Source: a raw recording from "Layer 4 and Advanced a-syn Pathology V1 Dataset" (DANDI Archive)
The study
Alpha-synuclein preformed fibrils, which seed Lewy-like aggregates, were injected into mouse primary visual cortex (V1), and neuronal calcium was imaged there in vivo in layer 4 (3-6 months after injection) and at an advanced stage of pathology (11-13 months).

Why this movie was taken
It is one of many recordings collected to follow V1 activity, here a spontaneous run in live Thy1-jRGECO1a mouse 1235 at 11 months. The file does not say whether this mouse got fibrils or was a control. Two-photon imaging of jRGECO1a, a red calcium indicator in excitatory neurons that brightens when they fire; it does not label aggregates. Left: fluorescence, fixed contrast. Right: same field, dF/F above each pixel's 30th percentile in this clip, black 0% to white +40%; fine speckle is noise, embossed edges are tissue motion. Imaged at 10 Hz, 4 raw frames averaged per movie frame (0.4 s apart), 0-59.6 s, an excerpt (raw frames 1298-1897 of 3000). Frames were rigidly aligned (largest shift 1 px) and smoothed in time and space, so brief or faint events are blurred. Bleaching not corrected. Scale and depth not given; the picture may be rotated or mirrored. The excerpt was not chosen for its content and may be uneventful.

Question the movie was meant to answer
What spontaneous calcium activity, if any, occurs in this field of V1, where and when?

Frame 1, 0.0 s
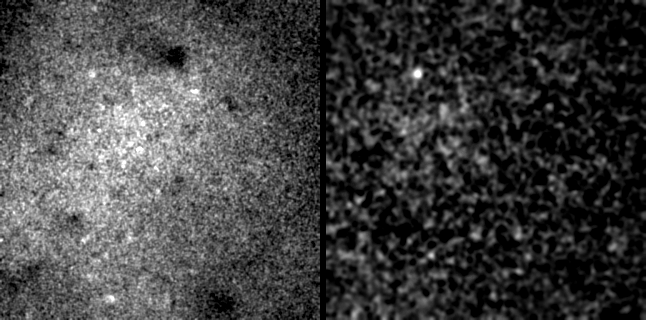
The field is a sheet of excitatory neurons and neuropil in V1 of a living 11-month-old mouse. When one of these neurons spikes, voltage-gated channels admit calcium, which binds jRGECO1a and brightens it within tens of milliseconds. Buffering and pumps then clear the calcium quickly: in other Thy1-jRGECO1a mice, V1 signals halve in about 0.11-0.18 s (PMC6181368), less than one frame here. Without a stimulus, thalamic and recurrent input and behavioural state drive this firing. The experiment asks whether alpha-synuclein pathology alters it, but this mouse's treatment is unknown and aggregates are not labelled.

Indicator-filled dendrites, axons and cell bodies give the diffuse glow, and few somata stand out. The larger dark gaps are probably blood vessels, which lack indicator; smaller ones could be vessels or unlabelled cells.

Most of the network is near baseline, but one compact structure is already active: its dF/F reaches the top of the scale and coincides with a small bright spot in the fluorescence. It could be a small soma or a process crossing the plane; without a scale I cannot say. An equally conspicuous spot near the opposite edge shows no matching dF/F, so its brightness is resting signal, perhaps indicator trapped in lysosomes, as reported in these mice (PMC6181368). The brightest neuropil is perhaps slightly raised, barely above noise.

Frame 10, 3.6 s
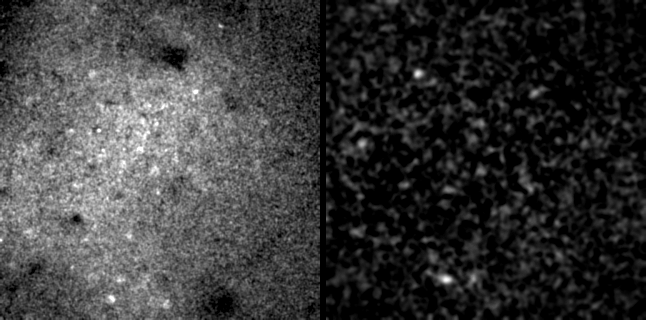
Firing begins with single structures in turn and then becomes briefly coordinated. The compact structure active at the start fades by 0.8-1.2 s, as calcium clearance after a short burst would produce. In its silent gap, one structure toward the opposite edge is raised at 0.8-1.2 s and a neighbour toward the near side edge at 1.2-2.0 s.

The first structure then returns in the same place, reaching the top of the scale from 2.4 to 3.2 s, so one cell or process probably bursts again. At 2.8 s it is joined by two central structures and one near the opposite edge, all strongly raised in the same frame. The mean fluorescence of the whole field is also about 4% above its usual level, with the surrounding neuropil lifted most around the first structure. Shared input to several cells and their neuropil is the simplest explanation, although chance overlap of four bursts cannot be excluded from one event.

The group separates as it ends: one central structure weakens by 3.2 s, both are gone by 3.6 s, the first structure is fading, and the one near the opposite edge is still strong. The steady bright spot near that edge still shows no dF/F, which supports resting signal rather than firing.

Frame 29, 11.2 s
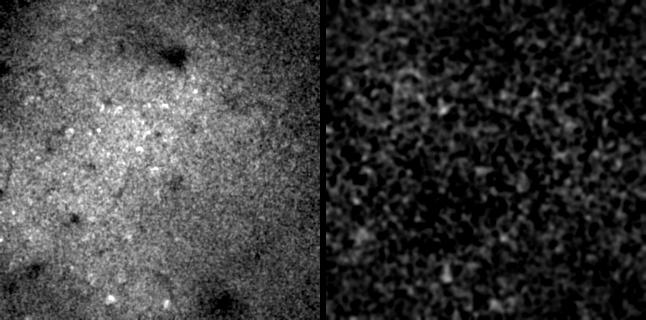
One central cell now dominates the activity, while the structures active at 3.6 s have fallen to near baseline by 4.8 s. The central cell first brightens briefly at 4.0-4.8 s, is weak again by 6.0 s, rises from 6.4 s and sits at the top of the dF/F scale from 7.6 to 10.0 s, with a matching brightening of its compact body in the fluorescence. It weakens at 10.4 s and is back near baseline by 11.2 s.

Because this indicator dims to half in a fraction of a second, a signal lasting about 4 s needs continued spiking, either a train or several bursts, with new calcium entering as the old is cleared. The clipped scale hides the peak and any separate bursts.

Other sources are weak. The structure near the side edge that fired at 1.2-2.0 s returns modestly at 6.4-7.2 s, with another below it. The surrounding neuropil is at its lowest around 7.2 s, about 5% below its usual level, so this cell's firing is not part of a field-wide rise. Neuropil recovers slightly from 10.4 s, after the cell's strongest phase.

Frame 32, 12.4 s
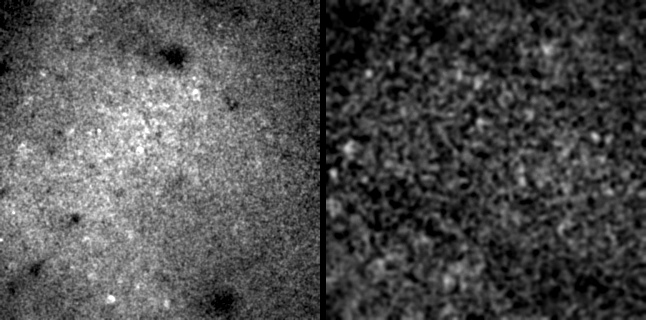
A weak rise in dF/F spreads across most of the field, building from 11.6 s and strongest here at 12.4 s, without any single cell firing strongly. Fluorescence is about 5-6% above its usual level. The likeliest source is calcium in the neuropil: many axons and dendrites each contribute a little when shared input arrives. In mouse V1, neuropil signals are known to vary together over at least 200 µm, much more than cell bodies do (PMC5519560).

Vessel-like gaps and resting bright spots stay in place and as sharp as before, within the grain of the image, so a marked shift of the plane is not needed to explain the rise. A small depth movement or a change in blood absorption could still contribute. Arousal or movement of the mouse could drive such input, but behaviour was not recorded here.

A few small spots stand above the raised neuropil at 12.4 s, two of them near the side edge and one central, at the place of a structure active at 2.8-3.2 s. They could be modest firing, but one or two frames above a raised background are weak evidence.

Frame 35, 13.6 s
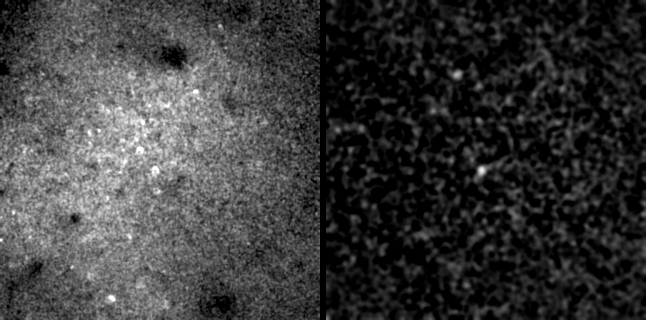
The widespread neuropil rise ends and the central cell fires again. The diffuse dF/F is maximal at 12.4-12.8 s, about 6% above the usual fluorescence, eases at 13.2 s and is gone by 13.6 s. Shared input that lasts about two seconds and then stops would produce this, since jRGECO1a follows falling calcium within a frame. The vessel-like gaps and resting spots keep their form throughout, which favours neuropil calcium over a change of plane, without excluding a small one.

Several small spots outlast a single frame during the rise: one on the dimmer side peaks at 12.8 s, and a central one stays raised from 12.4 to 13.2 s. These are probably cells or processes joining the same input weakly, and they fade with it.

At 13.6 s the body that dominated from 6.4 to 10.4 s is high again in dF/F, in the same place, against a now quiet surround. Its return after the neuropil has fallen suggests that it fires on its own schedule. A faint line leading from it may be a dendrite, though it is near noise. A weaker spot lies toward the large dark gap.

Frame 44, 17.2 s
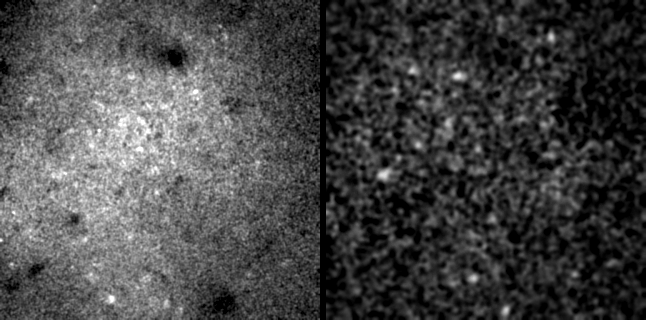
Activity passes from the sustained central cell to a scattered set of others. The central cell stays high from 13.6 to 15.6 s and is near baseline by 16.0 s although its faint body remains, as when repeated spiking stops and calcium is cleared. A second structure, toward the large dark gap, brightens at 14.4 s, weakens at 14.8 s and is gone by 15.2 s, as after a short burst.

A separate neighbour of the central cell rises at 15.6 s, while the first is still raised, and is strong at 16.0 s. A few structures nearer the side edge are raised with it. The brief overlap allows a local interaction between the two, but one handover does not show it.

By 16.8-17.2 s another group is raised, including the weaker spot of 13.6 s, and the neuropil rises with it, to about 4% above its usual level at 17.2 s. Several spots persist in place over both frames, so calcium entry is likely. The joint rise of cells and neuropil fits weak shared input, as at 2.8 s, although the individual spots do not peak in the same frame.

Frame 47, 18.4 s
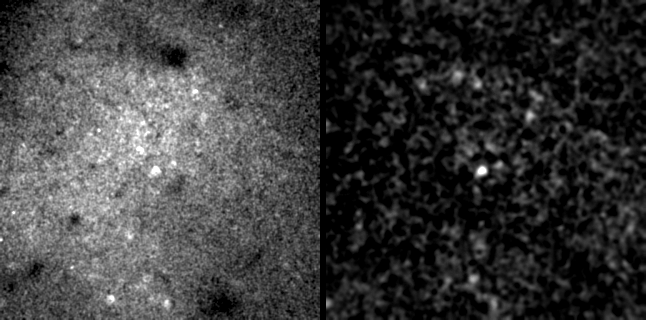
The same central cell that dominated at 6.4-10.4 and 13.6-15.6 s fires a third strong episode as the weak diffuse rise subsides. It is near baseline at 17.2 s, clearly raised at 17.6 s, and at the top of the dF/F scale at 18.0 and 18.4 s, with its body brightening in the fluorescence. At this peak the body has a slightly dimmer centre, as a soma would if its nucleus held little indicator. A spike burst probably keeps calcium entry ahead of clearance, although clipping hides the peak. Intervals of several seconds between its episodes suggest recurrent bursting.

The neuropil falls from about 4% above its usual level at 17.2 s to near it by 18.4 s while the cell is still climbing. The burst therefore does not simply follow the field-wide signal.

Elsewhere, the strong spot nearer the side edge fades by 18.0 s. Neighbours toward the large dark gap peak in turn, at 17.6 and 18.0 s, and then weaken, and one on the dimmer side is also raised at 18.0 s, suggesting staggered rather than synchronous firing.

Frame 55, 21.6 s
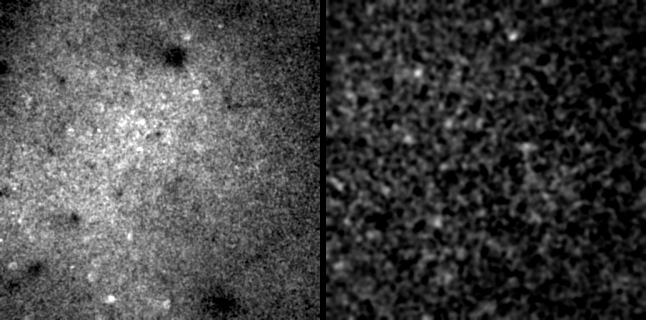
The central cell stops firing as the field falls into a quieter spell. Its dF/F drops from the top of the scale at 18.4 s to weakly raised at 18.8 s and is gone by 19.2 s. Clearance alone can explain this, because the indicator halves its signal within a fraction of a second once spiking ends. The neighbour that fired at 16.0 s is raised again at 18.8-19.2 s and indistinct by 19.6 s, so the pair once more follow each other.

At 19.2-19.6 s the strongest signal is a structure toward the opposite edge, in the place that was active at 0.8-1.2 s; it has gone by 20.0 s. At 20.0-20.4 s most of the network is near baseline, with a short elongated structure weakly raised, possibly a stretch of dendrite carrying calcium.

By 21.2-21.6 s the weak diffuse rise returns. A compact body beside the large dark gap is raised in both frames, and so is the structure that was active at the very start, now firing more weakly in the same place. Persistence in place favours calcium entry. Whether one shared input raised these cells and the neuropil together remains unproven.

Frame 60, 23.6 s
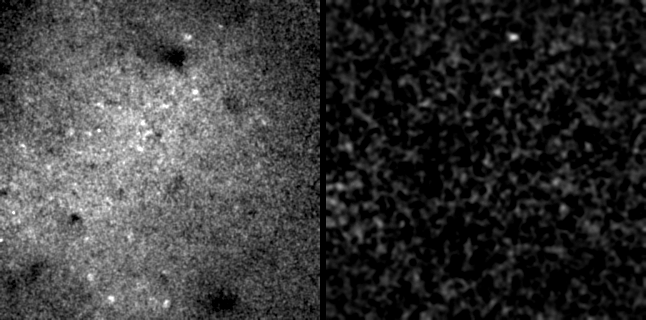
One cell or process beside the large dark gap keeps a raised calcium signal while the rest of the network falls toward baseline. Its compact body stays in place and above the surround in every frame from 21.2 s, and is most distinct at 23.6 s, after the diffuse rise has gone. Repeated spiking is the likely cause, since calcium from one burst would have been cleared within about a second.

The diffuse rise peaks at 22.0 s, about 4% above the usual fluorescence, and is stronger toward the side edge than on the dimmer side. It eases from 22.8 s and is nearly gone by 23.6 s. A rise that is uneven across the field, with the vessel-like gaps unchanged, fits neuropil calcium better than a uniform optical change. The structure active at the start stays weakly raised until 22.0-22.4 s, and the other compact spots of 21.6 s are lost by 22.8 s, so their firing stays unproven.

Two separate structures, one near the side edge and one between the large gap and the brightest neuropil, peak together at 23.2 s and weaken by 23.6 s, perhaps brief bursts.

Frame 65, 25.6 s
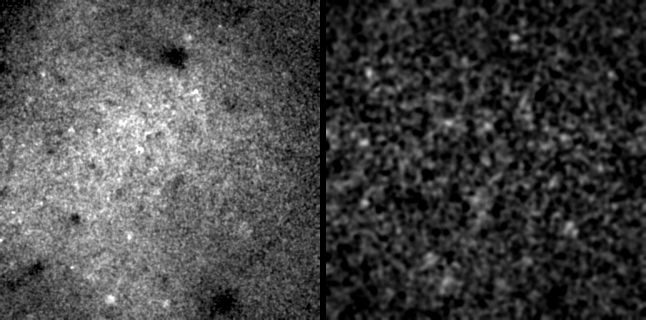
The network passes through a quiet lull and then returns to the weak, widespread dF/F rise. The cell or process beside the large dark gap weakens at 24.0 s and is nearly lost by 24.4 s, consistent with calcium clearance. It rises again in place at 24.8-25.2 s, perhaps from a new burst.

During the lull, a structure on the dimmer side of the field becomes the strongest signal. It is faint from 23.6 s, peaks at 24.4-24.8 s and is indistinct by 25.6 s, so modest firing is plausible. A broader, soma-like patch farther from the large gap appears in both fluorescence and dF/F at 25.2-25.6 s and could be a firing neuron. A few spots nearer the side edge and in the brightest neuropil are raised with it.

The diffuse rise starts at 24.8 s and reaches about 4% above the usual fluorescence at 25.6 s, lifting most of the field. Gaps and resting spots hold their form, so weak activity shared by many axons and dendrites is the likelier source. It begins after the dimmer-side structure has fired, so that single source does not follow it.

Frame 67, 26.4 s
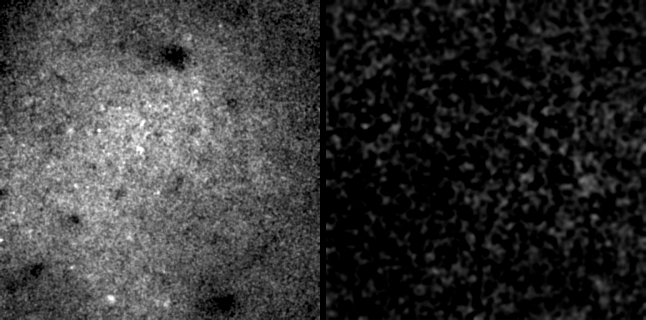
The network's calcium signal falls abruptly to slightly below its usual level, and no cell is firing detectably at 26.4 s. The weak diffuse dF/F eases at 26.0 s and then collapses, leaving only faint patches, mostly on the dimmer side of the field. The body beside the large dark gap loses its signal by 26.0 s. The soma-like patch and a spot on the opposite side weaken but hold on at 26.0 s, then disappear, consistent with clearance after modest firing.

A pause in shared input, followed by clearance, can return the neuropil to baseline at this speed, because the indicator's signal halves in a fraction of a second once calcium stops entering. The vessel-like gaps and resting spots look the same before and after, so a loss of focus is not needed. The dimness therefore probably reflects a real lull, though spikes too few to raise calcium above the noise would be missed.

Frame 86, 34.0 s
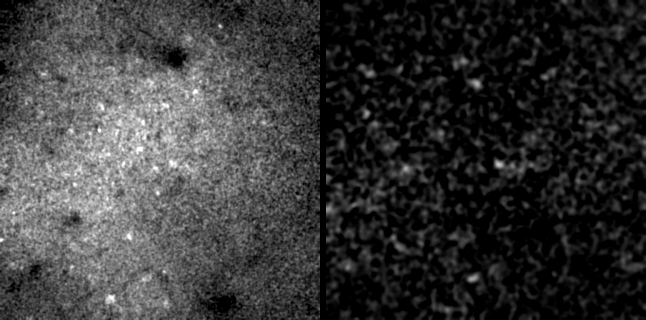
The network stays mostly quiet, then returns to sparse firing, with different cells or processes active in turn. At 27.6 s dF/F is still low. At 28.4-29.2 s a weak rise covers the dimmer side of the field and leaves the side-edge half near baseline, with its strongest patch beside the small gap beyond the brightest neuropil. Such a regional rise fits local neuropil activity better than an optical change of the whole image. It is nearly gone by 30.4 s.

Single structures then stand out: one near the side edge at 30.0-30.4 s, one on the dimmer side at 31.2-31.6 s, and the compact body beside the large dark gap at 32.8-33.2 s. That body also brightens in the fluorescence, so a spike burst is likely, and it has faded by 34.0 s. It is the same body that was active at 21.2-25.2 s.

From 33.6 to 34.0 s a central structure is raised in both views, along with a few scattered spots, while the neuropil is low. It is the neighbour that fired at 16.0 and 18.8 s, not the cell that dominated until 18.4 s. The spots may share input, but synchrony is not established.

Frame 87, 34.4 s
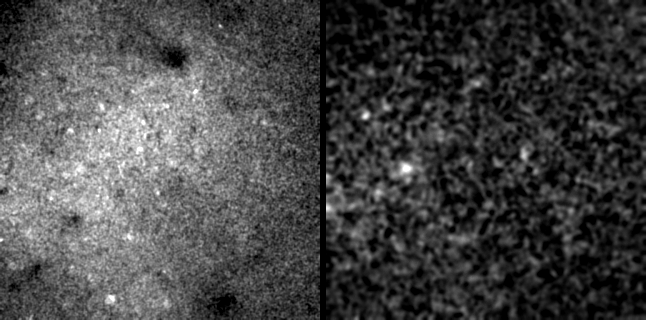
Activity shifts from the central neighbour to a cell or process between the brightest neuropil and the side edge, as the whole network brightens. That structure was already weakly raised at 34.0 s. It now reaches the top of the dF/F scale, and a compact body brightens at the same place in the fluorescence. A rise that begins before this step and builds in place probably reflects calcium entering during a spike burst. A smaller neighbour strengthens with it; shared input could explain both, but two structures in two frames do not establish synchrony.

The central structure loses nearly all its signal within 0.4 s, and the spots near the opposite edge fade with it. For this fast indicator, the end of a burst is enough to explain that.

In the same step the neuropil climbs steeply from its low at 33.6 s, strongest toward the side edge where the two structures lie. Local axons and dendrites are therefore probably active together with them, rather than these cells firing against a silent background.

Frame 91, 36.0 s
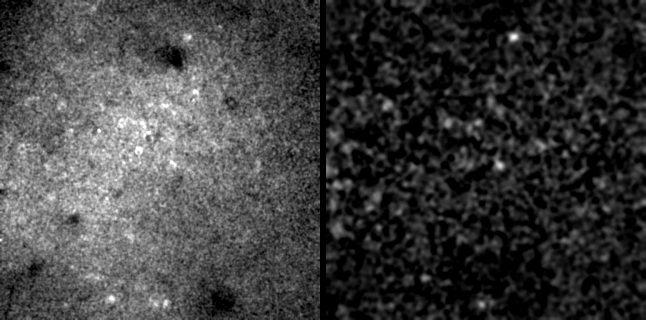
Firing passes from the cell or process between the brightest neuropil and the side edge to others, ending with one beside the large dark gap. The first stays at the top of the dF/F scale at 34.8 s, weakens at 35.2 s and is lost by 36.0 s; a burst that tapers off fits this better than one abrupt stop. Its smaller neighbour fades sooner. A third structure nearby rises at 34.8 s, holds through 35.6 s and then weakens, so these cells or processes are staggered rather than synchronous.

The body beside the large gap, on the side away from the brightest neuropil, is clear at 35.6-36.0 s in both views, where it fired at 32.8 s. The neighbour of the earlier central cell, active at 34.0 s, also builds again from 35.2 s, and a central pair is raised at 35.6 s.

All this rides on one of the larger neuropil rises so far: the field is about 5% above its usual level at 34.8 s, stays raised to 35.6 s and falls by 36.0 s. One bout of shared input could raise the neuropil throughout while individual cells take turns.

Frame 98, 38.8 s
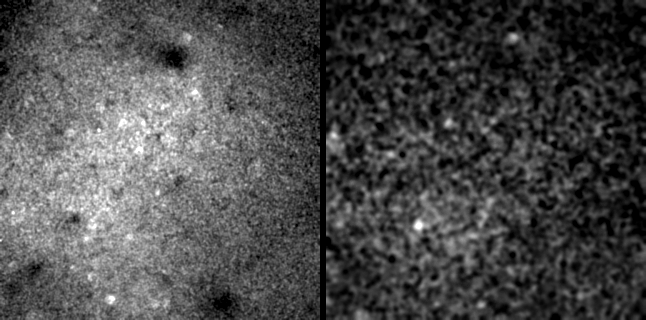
The cell or process beside the large dark gap sustains its calcium signal while others take turns. It weakens from 36.0 to 36.8 s, is strong again at 37.2-38.0 s, then fades. Renewed spiking is likely, since calcium from the first burst would have been cleared well before.

Toward the side edge, one structure is brightest at 36.4 s and nearly gone by 37.6 s. Another, already raised at 35.2-35.6 s, returns at 37.2-38.0 s with a matching compact body and is lost at 38.8 s. A third, beside a small vessel-like gap, appears at 38.4 s and reaches the top of the dF/F scale at 38.8 s. This staggering suggests separate bursts rather than a synchronous event.

The surrounding neuropil dips at 36.4-36.8 s, then rises in steps to about 5% above its usual level at 38.8 s, first toward the large gap and finally in a broad patch around the third structure. A patch that moves and settles where a cell is firing fits local neuropil input better than a change in the imaging plane.

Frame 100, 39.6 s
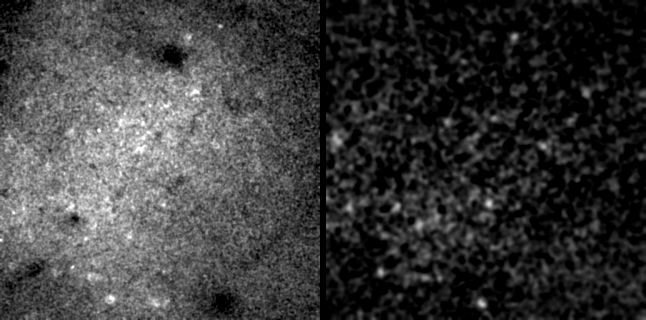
The cell or process beside the small vessel-like gap ends its calcium event, while two others become active. It stays near the top of the dF/F scale at 39.2 s and is only weakly raised at 39.6 s, as calcium clearance after a burst would produce. A structure farther into the field rises at 39.2 s and holds at 39.6 s. Another, between the steady bright spot and the dark gap near the same edge, builds from a faint signal at 38.8 s and stays strong, with its body brightening in the fluorescence. The persistence and staggered onset of these two favour separate spike bursts. A central structure is also raised at 38.8-39.2 s and then fades.

The neuropil patch around the first structure continues at 39.2 s, then drops with the rest of the field at 39.6 s, from about 5% above the usual level to near it. The fall is steep, but this indicator can follow shared input that stops within a frame. The vessel-like gaps do not change measurably, so a depth shift is possible but not shown.

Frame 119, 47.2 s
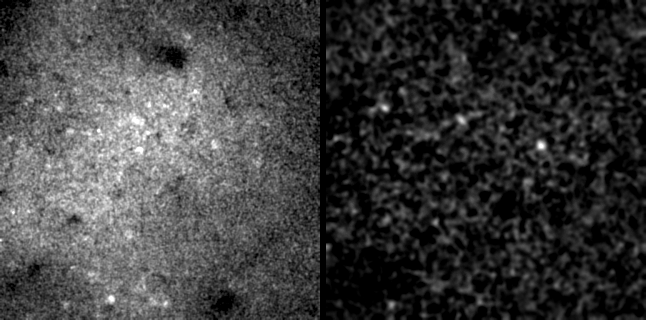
Two cells or processes fire repeatedly in this interval. One, on the dimmer side of the brightest neuropil, rises to a strong signal by 40.4-41.2 s, is near baseline at 42.0-43.6 s, returns from 44.4 s and reaches the top of the dF/F scale at 46.4-47.2 s, with its body distinct in the fluorescence. Its return in place suggests an early burst, clearance, then renewed and stronger spiking.

The other, more central, brightens at 42.0 s against a very quiet field, dips at 42.8 s and peaks again at 43.6-44.0 s before fading, so it probably bursts twice. The two alternate rather than fire together. The two structures that became active at 39.2 s lose their signal by 40.8 s. Another appears near the side edge at 44.8 s. At 46.0 s the structure that was active at 34.8-35.6 s, nearer that edge, is strong again and stays raised to 47.2 s.

The neuropil is low at 41.6-42.0 s and again at 44.8-45.2 s. Between them it rises mainly toward the side edge, around the small vessel-like gap, which suggests regional input. The new spot in the brightest neuropil at 47.2 s is probably the start of another event.

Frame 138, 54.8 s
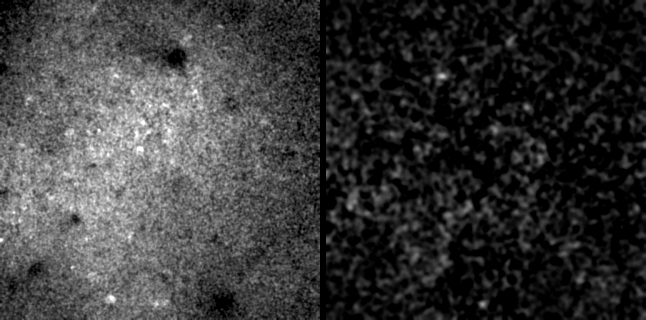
Two bursts in the brightest neuropil open the interval, the cell on its dimmer side fires once more, and activity then thins to weak, scattered signals. The spot that appeared at 47.2 s reaches the top of the dF/F scale at 47.6 s, and a close neighbour follows at 48.0 s as the first declines; both are weak or gone by 48.8 s. The neuropil is mildly raised meanwhile, so shared local input could have driven them one after the other.

The dimmer-side cell is lost at 48.4 s, reappears faintly in place at 49.2-49.6 s and is strong at 51.2-51.6 s, with its body again distinct in the fluorescence, before returning to baseline by 52.4 s. This fits another spike burst followed by calcium clearance. A different central structure is raised at 49.2-50.0 s, with a matching compact body, in the place active at 38.8-39.2 s. The body beside the large dark gap is also briefly raised at 50.0 s.

Around 52.4-52.8 s the network is near its quietest, about 4% below its usual level. Two structures toward the large gap stand out modestly at 53.2-53.6 s; another nearby is raised at 54.8 s. Neuropil dF/F rises weakly toward the side edge, as in several earlier regional rises.

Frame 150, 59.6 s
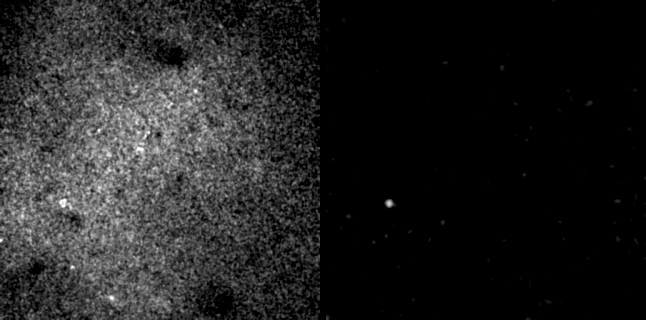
The network fires a few staggered bursts over a regional neuropil rise, then loses its measured signal almost everywhere at the end. The cell or process beside the large dark gap, active in several earlier spells, peaks at 56.4-56.8 s with a matching compact body and then fades. The recurrent dimmer-side cell is raised again at 57.6-58.4 s, probably from renewed firing. A central ring-like body, most likely a soma with its nucleus dark, is strongest at 58.4 s and fading at 58.8 s. The neuropil rise at 56.4-57.2 s is concentrated toward the side edge, locally 10-15% above baseline while the dimmer side stays within a few per cent, so it is probably local activity.

Fluorescence then falls from 58.8 s, to about 11% below its usual level at 59.2 s and 15% at 59.6 s. The loss is similar across the field, and the steady resting-signal spot dims by a similar fraction. That argues against network silencing and for an optical loss; landmarks stay in place, so its cause, whether slight depth motion, absorption or instrument, is not shown.

Against this dimming, one body beside the small vessel-like gap brightens at 59.2 and 59.6 s. A burst is likely, but with no later frame, entry into the plane cannot be excluded.

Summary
In this V1 field, spikes open voltage-gated calcium channels, jRGECO1a brightens, and calcium buffering and extrusion return the signal toward baseline, with a half-decay of about 0.11-0.18 s in other mice of this kind (PMC6181368). Over 59.6 s, single compact cells or processes signalled in turn while most of the network stayed near baseline. One was active at 0.0 s, joined three others at 2.8 s, and returned weakly at 21.2-22.0 s. One central cell fired repeatedly, at 4.0-4.8, 6.4-10.4, 13.6-15.6 and 17.6-18.4 s; its neighbour fired at 15.6-16.4, 18.8-19.2 and 33.6-36.4 s. A body beside the large dark gap, probably a vessel, was active at 21.2-25.6, 32.8-33.2, 35.6-39.2 and 56.0-57.6 s. A cell on the dimmer side of the brightest neuropil was active at 40.4-41.6, 44.8-47.2, 51.2-51.6 and 57.6-58.4 s. Weak rises of about 2-6% spread through the neuropil for one to a few seconds, largest near 12.8, 34.8 and 38.8 s, and some covered only part of the field. Landmarks kept their form, so these were probably neuropil calcium rather than marked movement in depth. The near-total signal loss at 59.2-59.6 s was probably optical, because resting fluorescence dimmed by a similar fraction across the field.

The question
The movie largely answers the question. Spontaneous activity is present: sparse, mostly asynchronous bursts from a few recurrent sources and many occasional ones, scattered across the brighter neuropil, around the large dark gap and toward one side edge, over weak neuropil rises that come and go. The best evidence is signals that rise in place over several frames with a matching compact body, at 7.6-10.0, 17.6-18.4, 34.0-35.2, 37.2-38.0, 46.4-47.2 and 51.2 s. The scattered spots at 17.2 and 25.6 s are weaker evidence, and the lone body at 59.2-59.6 s lacks a later frame to confirm it. Four structures and the neuropil rose together at 2.8 s, but one event does not establish synchrony. Neuropil activation is likely, not proven. Cell identity, spike counts and any effect of alpha-synuclein cannot be read here.

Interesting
1. A few sources account for much of the strong activity, and they take over from one another: the central cell in the first 19 s, the body beside the large gap in several spells from 21 s, and the dimmer-side cell from 40 s. They could be bursting or unusually excitable neurons. In mice with fibrils injected into the striatum, somatosensory layer 2/3 neurons showed more spontaneous activity and synchrony (PMC8643497). Confidence is high that these sources recurred, low that they are abnormal. The full recording, a depth stack and comparison of fibril-injected and control mice would test this.

2. The spot near the edge opposite the early active structure stayed bright without matching dF/F. It could be indicator trapped in lysosomes, known in these mice (PMC6181368), or age-related lipofuscin. Confidence is high that it is not firing, low on its identity. Spectral imaging in life, then lysosome and phospho-synuclein staining of the same site, could separate these.

3. Neuropil rises were mostly field-wide, but some were confined to one side, such as the dimmer side at 28.4-29.2 s and the side edge at 56.4-57.2 s. In mouse V1, neuropil signals are coherent over at least 200 µm (PMC5519560). Confidence is moderate that these are calcium, low on what drives them. Simultaneous locomotion and pupil recording, with a calcium-insensitive second fluorophore, would separate input from small movements or blood absorption.

